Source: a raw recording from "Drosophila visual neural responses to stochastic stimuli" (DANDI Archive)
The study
The authors image neurons of the motion-detection circuit in the optic lobe of living fruit flies by two-photon microscopy during visual stimulation. They alter ion channel expression in single cell types to ask how the timing of excitatory and inhibitory inputs relates to the speed tuning of motion detection.

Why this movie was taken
It is one of many recordings, collected to measure the response dynamics of individual cell types. This is a female control fly with no manipulation listed (CT1_GC6f); other flies carry RNAi against the calcium channel cacophony in CT1. The inhibitory amacrine cell CT1 expresses GCaMP6f (brighter when calcium rises; 930 nm excitation). One grey fluorescence panel. Raw frames 5069-5848 of 11577, averaged in fours: 195 frames, about 0.31 s apart, 0 to 59.69 s, based on the stated 13 Hz (the series header says 3 Hz, taken to be an error). Averaging hides faster changes. 1 px smoothing, fixed contrast, gamma 0.9, enlarged 2x; apparently already motion-corrected, so jumps or black margins are possible; no bleaching correction. Stripes or uniform flicker are probably stray stimulus light. Stimulus content and times, scale, orientation and exact optic-lobe region are not given. The excerpt was not chosen for content and may be uneventful.

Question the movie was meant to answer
Does calcium signal in CT1 change over time during a visual stimulus session, and if so where and with what time course?

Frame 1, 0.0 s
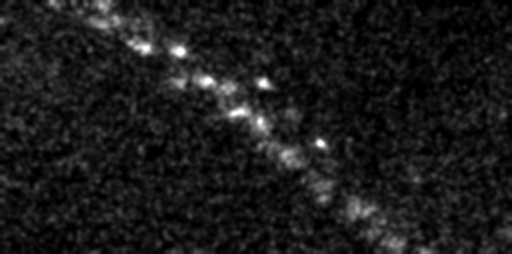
CT1 is a single wide-field amacrine cell, one per optic lobe, that works as hundreds of small units. From other studies, it places a terminal in nearly every column of medulla layer 10 and of lobula layer 1, joined by thin neurites that keep neighbouring terminals largely isolated electrically. Columnar inputs drive the medulla terminals at light increments and the lobula terminals at decrements, and CT1 is thought to release GABA onto T4 and T5 dendrites, helping shape their direction and speed tuning. Cacophony, the voltage-gated calcium channel targeted in other flies, probably helps set how quickly calcium rises in these terminals; this control fly supplies the intact response.

Here one layer of CT1 terminals is cut nearly edge-on, forming a slanting chain of beads, most likely single columnar terminals or small clusters, with a few bright ones lying just to one side. Whether this is the medulla or lobula layer cannot be told. Several terminals in the middle of the chain already carry strong GCaMP6f signal, while those farther along are dimmer and more diffuse. A single frame cannot separate higher calcium from more indicator or better focus, so this is only a baseline: uneven, with no response yet shown.

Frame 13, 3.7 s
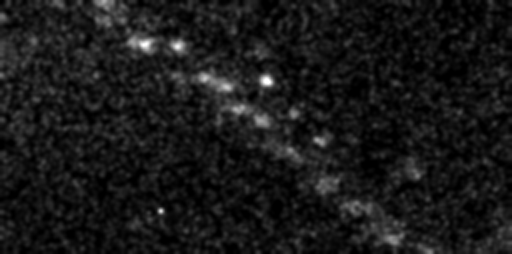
CT1's terminals fluctuate around the uneven baseline and settle slightly lower, nearly all of them together. By 3.4 to 3.7 s almost every chain terminal is below its own level for the first 3 s, by about 5 to 35%, the farther one most. The path is not smooth: most dip by 0.6 s, recover briefly at 0.9 s, hold roughly steady to about 3.1 s, then fade. One terminal near the bright end dimmed within 0.6 s and regained most of its signal by 3.7 s, so local differences ride on the shared decline. The bright terminal just beside mid-chain stays as strong as before, which argues against a fall in laser power.

A modest loss of drive across many columns would fit, with GCaMP6f smoothing the calcium changes over hundreds of milliseconds. But the terminals also shift and change shape slightly, so small movements in and out of focus, plus noise, could produce much of this. From about 1.2 s the background begins to flicker, probably stray stimulus light, yet the chain does not brighten with it. No stimulus-locked response can be claimed yet.

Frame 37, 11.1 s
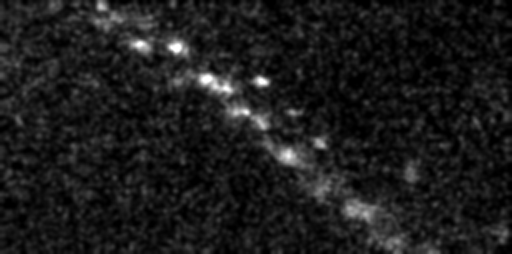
CT1's chain terminals brighten together twice, at 9.5 and 11.1 s, with a clear fall between. Most of the chain is dim at 4.9 s, flickers back through 5.5 and 6.5 s, then stays low until 9.2 s. Within the next 0.3 s all the main terminals rise, by about a third on average; by 10.2 s they have lost that gain, and by 11.1 s they have regained it. The farther terminal swings most: it stands out at 9.5 s, is diffuse at 10.2 s and is a bright spot again at 11.1 s. Neighbouring terminals can change together even if they are electrically isolated, probably because they share visual drive, which would open calcium channels in many columns at once.

The bright terminal just beside the chain barely changes, which argues against laser power or simple defocus as the cause, except that it may be near display saturation. The background flicker stops near 6 s, so both rises come while the probable stimulus light is steady. They are candidate calcium rises, brief and not yet tied to a stimulus; tissue moving through the focal plane remains an alternative.

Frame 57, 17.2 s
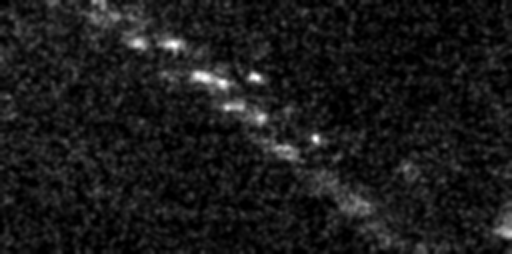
CT1's rise at 11.1 s does not last, but the whole chain brightens again near the end of this interval. The terminal farther along the chain fades within about a second and is faint at 13.2 s, and the layer reaches a low near 14.8 s. A calcium transient cleared by pumps and buffers, reported by GCaMP6f's own decay, could produce a fall this quick. As that terminal fades, the small one just beside it becomes a compact spot at 13.2 s; different columnar inputs or a slight tilt would look the same.

From 16.0 to 16.9 s every main chain terminal strengthens, raising the layer's signal by about half, to the level of the 9.5 and 11.1 s peaks. The background flicker runs from about 11.4 to 16.5 s, so the chain was mostly weak during it and peaked as it ended; one such coincidence does not show a response. At 17.2 s the terminals shift and smear together, the chain dims, and a bright structure appears at the field's edge, more likely carried into view than newly active. Movement therefore accompanies this fall, and a stimulus response remains unproven.

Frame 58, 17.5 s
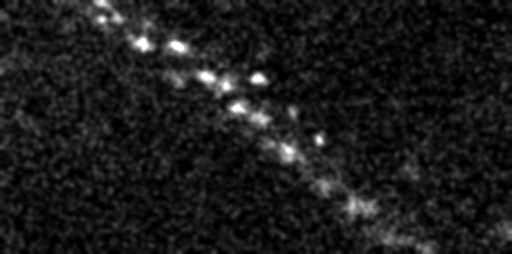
CT1's chain of terminals regains its signal within a single 0.3 s step, returning to the brightness it had at 16.9 s. At 17.2 s several mid-chain terminals were drawn out sideways into short bars, as expected if the brain moved while the averaged frames were collected. Now they are separate round spots, the chain has shifted slightly, and the structure at the field's edge has faded, so tissue settling explains the change of shape.

Settling within the plane does not explain all of the brightness, because sideways smearing only spreads light: the signal summed across the whole layer also rises, by about 30%. Either the terminals had briefly left the focal plane at 17.2 s, or calcium rose again as columnar drive returned, and GCaMP6f can rise this fast. The farther terminal gains a bright core and both ends of the chain strengthen, but so does the bright spot beside mid-chain, which favours some refocusing. The likeliest reading is a layer-wide bright phase that began by 16.9 s, interrupted by a movement at 17.2 s. Movement and calcium cannot be separated here.

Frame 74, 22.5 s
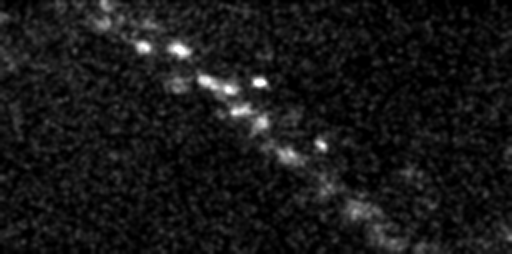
CT1's bright phase fades over about a second after 17.8 s, then the chain returns to its ordinary fluctuating level. The fall is stepped: signal drops by 18.2 s, partly returns at 18.5 s and is lowest at 18.8 s, when the farther terminal has lost its bright core. The structure at the field's edge is prominent in that frame, so movement probably deepens the dip. Most terminals are back to a middling level by 19.1 s and stay there, with small swings, until 21.2 s. Several then strengthen within 0.3 s, weaken by 22.2 s and strengthen again at 22.5 s, when the terminals toward the brighter end and the mid-chain pair are strong while the farther terminal remains below its 17.5 s level.

A calcium transient cleared over a second and followed by renewed input to some columns would fit, with GCaMP6f reporting each terminal's local calcium, but depth changes could also sort them this way. The bright spot beside mid-chain dips near 20.3 s, so it is not a perfectly steady reference. The background flicker, absent since about 16.6 s, resumes near 21.8 s; the 21.5 s rise slightly precedes it, so visual drive remains unproven.

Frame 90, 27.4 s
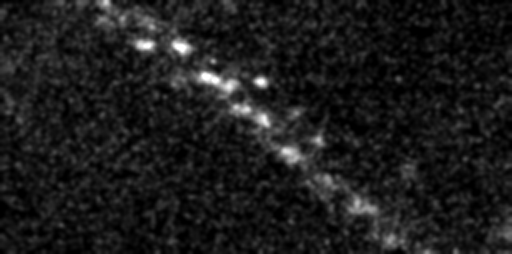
CT1's layer shows no sustained calcium change over these 5 s, but its terminals brighten together at the end. They lose about a quarter of their signal just after 22.5 s, being weakest at 22.8 s, partly return by 24.0 s and then hover with small swings. At 26.5 s they form a smeared band while the structure at the field's edge is prominent, so tissue movement explains that loss of definition. By 27.1 to 27.4 s nearly every chain terminal is distinct and stronger, raising the layer's signal by about a third over 26.8 s. Most of that rise comes within 0.3 s, as calcium entry driven across many columns could produce, though refocusing after the movement could contribute. It comes as the background flicker that began near 21.8 s ends.

One local contrast recurs: the small terminal beside the farther chain terminal is compact at 25.8 s but faint and diffuse at 27.4 s, while the farther one regains a bright core. This reverses their exchange near 13 s. Different columnar inputs could produce it, but a small tilt moving one out of focus as the other comes in is at least as likely.

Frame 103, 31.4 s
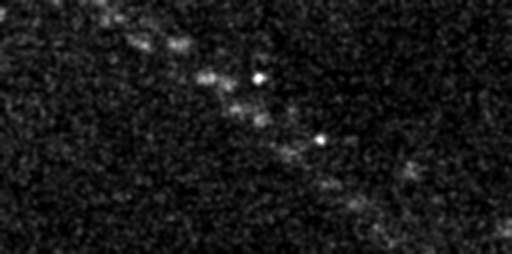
CT1's chain of terminals dims almost together at the end of this interval, the clearest layer-wide change so far. The terminals weaken modestly by 28.0 to 28.6 s, hold or partly recover through 30.8 s, then drop within about 0.6 s. The farther terminal, still bright-cored at 30.8 s, is only a faint smear at 31.4 s. A shared loss of columnar drive, followed by calcium clearance and GCaMP6f decay, could be this fast.

The two compact spots beside the chain do not follow. The one near mid-chain stays bright and the farther one is now sharp and strong, which argues against a fall in laser power or motion blur. But a depth shift could bring these spots into focus as the chain leaves it, and another faint off-chain structure also strengthens. The farther pair's earlier exchanges may therefore reflect chain versus off-chain position rather than different columnar inputs, and the compact spots may not be terminals of this layer at all. Whether the drop lasts is not yet shown.

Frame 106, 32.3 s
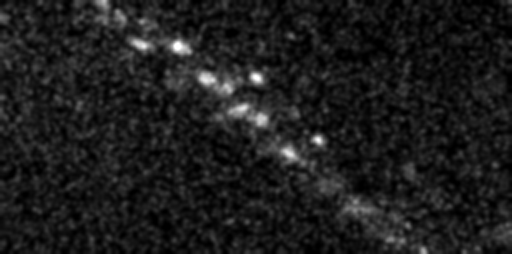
CT1's chain of terminals recovers almost as one, so the drop at 31.4 s was brief rather than a lasting loss of calcium. Most terminals are still weak at 31.7 s, although one toward the brighter end has already strengthened; the rest climb through 32.0 s, and by 32.3 s the mid-chain terminals and the farther one are again compact and bright. Calcium entry as columnar drive returns to many columns could produce this stepwise rise over about 0.6 s, and GCaMP6f is fast enough to report it. The background flicker, quiet through the drop, resumes about when the chain recovers.

The off-chain structures do not mirror the recovery. Both compact spots stay about as strong as during the trough, within their usual frame-to-frame variation, and only the faint off-chain patch fades. During the trough the layer kept the same pattern of terminals at roughly two thirds strength and did not blur or shift beyond its ordinary jitter. A common fall and return of calcium fits that better than the layer leaving the focal plane, but movement in depth was not measured and cannot be excluded.

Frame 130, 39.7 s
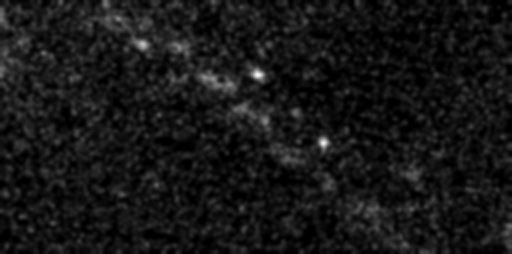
CT1's chain of terminals stays near its usual level for most of this interval, then dims almost together in the deepest trough so far. Before it there are modest dips near 34.8 s and, a little deeper, at 36.6 s, and at 39.1 s the terminals are still bright. Within 0.6 s the layer then loses about 60% of its signal: by 39.7 s the mid-chain terminals are faint patches near their usual positions and the farther one is almost lost, while one toward the brighter end keeps a weak core. Withdrawal of shared columnar drive, with calcium extrusion and GCaMP6f decay, could produce this fall.

The drop resembles the one at 31.4 s: both compact spots beside the chain stay bright, so laser power did not fall, and the layer does not shift sideways. The farther spot was also strong alongside a bright chain at 33.5 and 36.0 s, so it follows its own course. That selectivity favours a real calcium fall in the layer, though a depth change remains possible. Both deep troughs come while the background flicker is quiet, but two drops some 8 s apart do not establish a stimulus rhythm.

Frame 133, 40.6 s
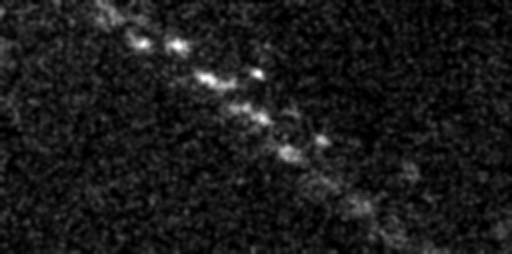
CT1's chain of terminals regains its signal within about 0.6 s, so the drop at 39.7 s was another brief trough. The terminals toward the brighter end and at mid-chain begin strengthening slightly by 40.0 s, while the farther terminal is still a smear. Most of the return comes in the next 0.3 s: by 40.3 s the farther terminal too is compact and the dim far stretch of the layer has gained signal, and the rise holds at 40.6 s. Returning columnar drive could reopen calcium entry in many terminals nearly together, and GCaMP6f can report a rise this fast. The one-frame lag is too little to claim activity spreading across columns.

The terminals barely shift sideways, and both compact spots beside the chain keep about the same strength from trough to recovery, as they did at 32.3 s. The layer therefore changes without its off-chain neighbours, which favours a shared calcium change over simple refocusing. Movement in depth would not necessarily show as a shift, so the calcium rise remains plausible but unproven.

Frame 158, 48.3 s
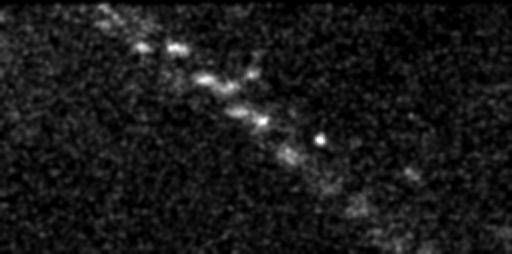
CT1's chain of terminals dims and recovers three times here, ending close to its 40.6 s strength. It dips briefly at 40.9 s and rebounds within 0.3 s to one of its brightest phases at 41.2 to 41.5 s. Signal then falls modestly by about 43.1 s, peaks again at 43.7 s and stays fairly strong through 46.8 s. By 47.1 s nearly every chain terminal has faded, the layer losing about 45% within one 0.3 s step, yet by 47.7 to 48.3 s the mid-chain ones are strong again while the farther one stays diffuse. Columnar drive that withdraws and returns across many columns could do this, with calcium clearance setting the fall.

The deepest troughs, near 31, 40 and 47 s, are roughly 7 to 8 s apart, too few to call a rhythm. This last one comes within about half a second of the background flicker stopping, but the flicker also stopped near 16.5, 26.8 and 37 s without such a fall.

In the 47.1 s trough the spot beside mid-chain stays bright, ruling out a laser drop; it then weakens as the farther spot sharpens, so these two follow separate courses. Tilt, depth shift or separate local inputs could explain them; the frame edge also shifts by 48.3 s, indicating movement.

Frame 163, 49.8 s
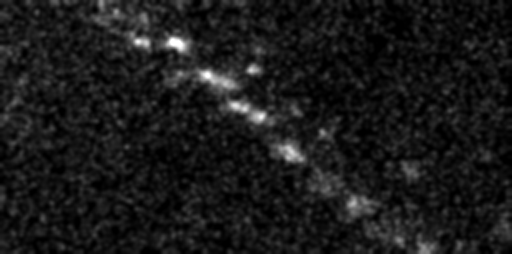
CT1's chain of terminals keeps most of the signal it regained after the 47 s trough, with a shallow dip and a late strengthening. The mid-chain terminals and those toward the brighter end soften around 48.6 to 48.9 s and stay modest until 49.5 s. By 49.8 s several are compact again, and one toward the brighter end is at its strongest of this interval. The farther terminal, diffuse at 48.3 s, gains a core from 48.9 s, and the dim stretch beyond it also gains some signal. Renewed columnar drive opening calcium channels in many terminals could do this, but the late rise rests on one frame.

The compact spot beside the farther terminal loses much of its brightness within 0.3 s, then stays faint. Calcium clearance with GCaMP6f decay could barely be that quick, so a small structure slipping out of focus is more likely. The whole layer also drifts slightly, supporting movement, while the spot beside mid-chain only flickers.

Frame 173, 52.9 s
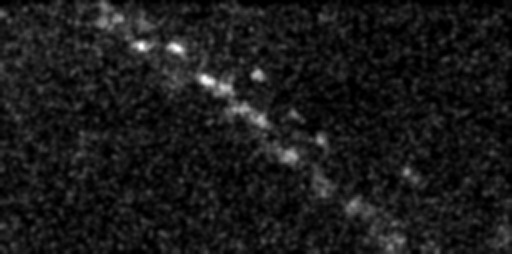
CT1's chain of terminals goes through another shared trough, then recovers. Signal is falling by 50.2 s and is lowest at 50.5 to 50.8 s, a little over half its 49.8 s strength. By 51.4 s the terminals toward the brighter end and at mid-chain are bright and compact again, and they hold through 52.0 s. By 52.9 s the lower mid-chain pair has faded while those toward the brighter end stay stronger, so the later decline is uneven.

The spot beside mid-chain is bright throughout the trough, which argues against a laser drop. The farther spot, faint since about 49 s, is still faint in it and partly returns by 51.1 s, so it cannot serve as a reference this time. Columnar drive withdrawn and restored across many columns, with calcium clearance between, fits the layer's unchanged pattern somewhat better than refocusing, though small depth shifts remain possible.

The deep troughs since 31 s are now about 8, 7 and 3.5 s apart, so they are not regular. The background flicker does repeat, about 5 s on and 5 s off, and this trough falls in a quiet phase. If that flicker marks the stimulus, the troughs are not locked to one moment in its cycle.

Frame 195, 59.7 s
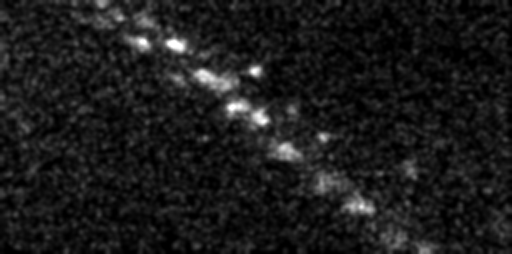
CT1's chain of terminals passes through one more deep shared trough just before the end and rebounds strongly. After a shallow dip at 53.2 s the layer brightens by 53.8 to 54.2 s, dips at 54.5 and 56.0 s, peaks again at 56.6 s and then holds to 58.5 s. Within 0.6 s it then loses half its signal, most terminals being weakest at 59.1 s. They remain dim at 59.4 s, but by 59.7 s the chain is as bright as at any time except 17.5 s, with the mid-chain pair strong and a core in the dim far stretch. Columnar drive withdrawn and then returned to many terminals, with calcium clearance and GCaMP6f decay setting the fall, could produce this.

Both compact spots beside the chain stay near their previous strength through the trough, so laser power did not fall and the loss is confined to the layer. This selectivity favours a calcium change over simple refocusing, though the layer shifts slightly and depth movement is not excluded. The background flicker has been quiet since about 57.2 s, so again the trough comes without it.

CT1 therefore ends with repeated, reversible fluctuations shared across its terminals, without net signal loss in the chain. Stimulus records and a motion control are needed to call them visual responses.

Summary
CT1 is one wide-field inhibitory neuron that, from other work, operates as many semi-isolated columnar units (PMC7069908). Each terminal receives local columnar input, admits calcium and probably releases GABA onto T4 or T5 dendrites (PMC8371135). Here one layer of terminals, medulla or lobula unknown, forms an uneven chain that is strongest at mid-chain and toward one end and dim and diffuse toward the other.

The terminals fluctuated reversibly, largely together, without a sustained response. The layer brightened briefly near 9.5, 11.1, 16.9 to 17.8, 27.1 to 27.4, 41.2 to 41.5 and 59.7 s. It lost roughly 35 to 60% of its signal in five short troughs, near 31.4, 39.7, 47.1, 50.6 and 59.1 s, each over within about 1.5 s. The chain showed no net loss. Changing columnar drive, followed by calcium clearance and GCaMP6f decay, fits the troughs better than sideways movement or blur, because the layer dimmed with its pattern kept; movement in depth is not excluded.

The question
This movie answers the question partly. CT1's GCaMP6f signal changes over time, throughout the chain of terminals, in brief shared falls and rises that each take roughly 0.3 to 0.9 s. The spot beside mid-chain staying bright during troughs rules out a laser drop. Movement did occur, most clearly at 17.2 s.

The background also flickers, probably stray stimulus light, in a cycle of about 10.2 s: some 5 s of flicker, then 5 s of quiet. The same cycle appears in three other control flies. If it marks stimulus epochs, the chain's mean signal was the same in both halves, so no average response to them is evident. The deep troughs fell in, or at the edge of, quiet phases, but five are too few to show locking. Without the stimulus record, neither a response to particular events nor true response kinetics can be established.

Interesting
First, chain terminals dim together while the spot beside mid-chain stays bright (39.7 and 59.1 s). Two other control flies show similar brief dips, many layer terminals falling to about half while some bright off-layer structures hold. This could mean shared columnar drive or common inhibition of CT1's inputs; selective loss of focus is less likely. Confidence: high in the pattern, moderate in a calcium cause. Test: align traces to the stimulus record and co-image a calcium-insensitive red marker.

Second, the spot beside mid-chain moves relative to the chain, mostly between about 30 and 47 s, and loses roughly 30% of its signal by the end, while the farther spot shifts less. The former could be a CT1 process crossing the layer obliquely, sampled at changing depth, rather than a columnar terminal. Confidence: high in the shift, low in its identity. Test: take a z-stack and trace both spots.

Third, terminals toward the far end stay dimmer and more diffuse throughout, yet follow the same rises and falls. Lower resting calcium, less indicator or a tilted layer could each cause this; tilt seems likeliest. Confidence: high in the gradient, low in its cause. Test: compare red-marker ratios across depths, and map receptive fields for each terminal.

